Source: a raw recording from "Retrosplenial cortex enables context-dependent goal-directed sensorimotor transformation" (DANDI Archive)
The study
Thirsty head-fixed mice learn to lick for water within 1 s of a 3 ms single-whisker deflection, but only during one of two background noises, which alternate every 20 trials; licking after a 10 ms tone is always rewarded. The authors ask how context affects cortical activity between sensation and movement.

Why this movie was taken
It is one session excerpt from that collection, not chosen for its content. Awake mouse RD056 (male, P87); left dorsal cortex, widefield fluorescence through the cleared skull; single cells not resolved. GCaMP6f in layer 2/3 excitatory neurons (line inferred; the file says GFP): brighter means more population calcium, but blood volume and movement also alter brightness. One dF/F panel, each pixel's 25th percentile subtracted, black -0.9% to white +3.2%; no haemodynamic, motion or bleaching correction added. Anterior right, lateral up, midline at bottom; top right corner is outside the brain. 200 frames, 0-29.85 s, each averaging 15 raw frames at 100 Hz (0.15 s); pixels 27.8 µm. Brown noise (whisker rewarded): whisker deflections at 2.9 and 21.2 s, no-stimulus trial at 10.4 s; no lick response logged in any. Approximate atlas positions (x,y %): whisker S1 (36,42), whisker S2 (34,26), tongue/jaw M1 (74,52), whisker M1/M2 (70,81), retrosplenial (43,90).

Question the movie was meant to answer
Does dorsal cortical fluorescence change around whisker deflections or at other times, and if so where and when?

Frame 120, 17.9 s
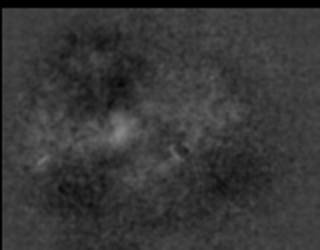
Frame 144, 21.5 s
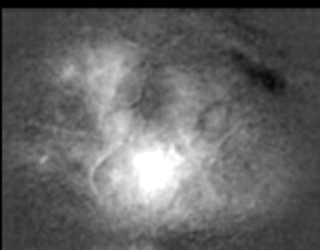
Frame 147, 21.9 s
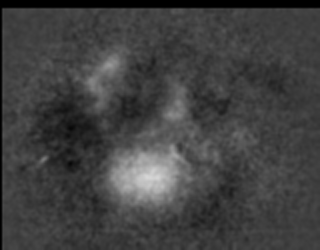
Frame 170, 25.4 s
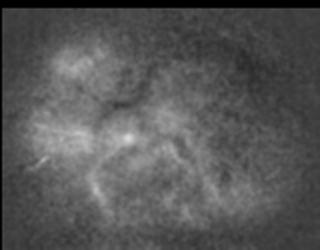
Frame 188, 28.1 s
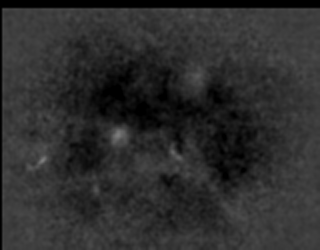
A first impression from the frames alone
After the largest burst, dark branching channels divide the active area into rounded islands. Seen: the compact bright area at 22.1 s becomes several rounded patches separated by dark branches at 22.9 s. The dark network remains at 23.9 s and is mostly gone by 24.6 s. Inference: dilating surface vessels probably absorb more light and shadow tissue that is still active. Discrete neuronal clusters that stop firing at different times are less likely. The local, delayed form sets this trough apart from the smooth, fast troughs such as 6.6 s, so one uncorrected movie may contain two kinds of trough.

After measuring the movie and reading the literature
Probable blood vessel shadows follow a brain burst
About one second after a burst of activity in one mouse's cortex, dark branches cut the bright area into islands; they match branches in that mouse's one other recording, and similar branches in two mice without a calcium sensor point to widened surface vessels blocking light.

What could not be tested comes first. There is no raw vessel image, reflectance or isosbestic channel and no movement record beyond licks, so I could not lay the dark branches over vessels, correct for blood, or prove that the mouse moved.

What is seen is one event. After the whisker deflection at 21.2 s, medial sensorimotor cortex brightens strongly; about one second later dark branches cut the bright patch into rounded islands and fade by frames 165-166. Using masks drawn only from the same mouse's other session, contrast between islands and channels reaches 0.84%, against a maximum of 0.31% in the 140 earlier frames. The two earlier bursts above 2% left little network.

The pattern is fixed in the tissue: it recurs in the one other movie of this mouse at the same pixels (r=0.72, shift-null SD 0.12). That alone would also fit fixed neuronal patches. The calcium-insensitive mice decide between them: 2 of 2 GFP mice show dark trees, repeating between events (r 0.42-0.87 in 4 of 4 comparisons), and a clear tree follows 4 of 5 lick bouts, the fifth being weak. The branches hardly resemble the vessel edges seen during movement (r=0.14), which speaks against simple displacement. Light absorption by surface vessels is my explanation, about 92%; that they are dilating arteries is inferred, about 75%.

Several measurements went against me. My first timing comparison with GFP was circular: arbitrary windows give a minimum near +1.80 s. One GFP trough had no lick near it. RD052's tree did not repeat in one comparison, and RD039's repeated weakly. Whether the shadow follows the burst or a movement is open: network strength correlates similarly with both across 17 overlapping windows, a pixelwise correlation favours the burst, and the early trough lies away from it. 'Still active' islands hold only in part: some re-brighten, but pooled islands fall to about zero by frames 156-157.

Could processing make this? Clipping at -0.9% thickens and merges branches, and the bright end hides the burst peak, but branches are plain at frames 151-152 with few clipped pixels. Baseline subtraction is a fixed image and cannot switch on for two seconds; 0.15 s averaging and mild smoothing only blur. This is a chosen-blind 30 s excerpt, so frequency cannot be estimated from it.

Nearest known work is PMC12119086, where GFP signals fall as vessels dilate, with PMC11931294 and PMC7556878 on movement-linked vascular responses. Nothing but this worked example is new: an ordinary blood artefact, and a warning against reading such dips as neuronal silence.

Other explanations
1) Discrete neuronal clusters stopping at different times, as sole cause: about 4%. Against: 2 of 2 GFP mice show branching trees. For: fixed patches could also recur in the same place; individual islands vary separately, so calcium probably contributes inside islands. 2) Brain displacement making vessel edges, as sole cause: about 3%. Against: r only 0.14 with the frame-144 pattern and 0.09 with the 144-145 difference; the true shift in RD039 frame 186 looks like paired edges. For: vessel outlines do sharpen at frame 144, and slow focus or height change after movement was not tested. 3) Processing (averaging, per-pixel baseline, smoothing, clipping): about 1%; see full report. 4) Blood absorption added to a calcium fall: likely for the smooth part of the trough; cannot be separated at one wavelength. 5) Two kinds of trough: described by fine structure at matched depth in 3 branched frames (one event) against 4 smooth frames; the cause of the smooth kind is untested.

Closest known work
Nearest: PMC12119086 (opened, passages): GFP in mouse cortex, two-photon and widefield, shows behaviour-linked signals inversely related to vessel dilation; same mechanism, different task and scale, vessel cross-section measured there and not here. PMC11931294 (opened, passages): with locomotion, draining-vein haemoglobin falls, then the arterial network rises; similar order to bright lines then dark tree in GFP mice here, measured by reflectance and over locomotion. PMC7556878 (opened, passages): arteries in forelimb/hindlimb cortex dilate selectively with locomotion; fits the medial site, diameters measured directly. PMC11177117 (abstract only): widefield system with haemoglobin channels. Left as new: only a worked example in this dataset that the pattern is fixed per mouse.

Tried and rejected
Timing comparison of a check dropped as evidence because template and timing shared frames (null). Burst size alone, versus movement, as predictor of the network: not separable. Whole-field brightness: rho 0.17, p 0.51. Pixelwise burst versus later trough, rho -0.61, favours local coupling to the burst, which goes against my caution, but pixels are not independent and both maps favour central cortex. Skewness: uninformative (-0.14 to 0.44). Cross-mouse templates: 0.01-0.06 at zero shift; best over all shifts 0.21-0.24, used as null only.

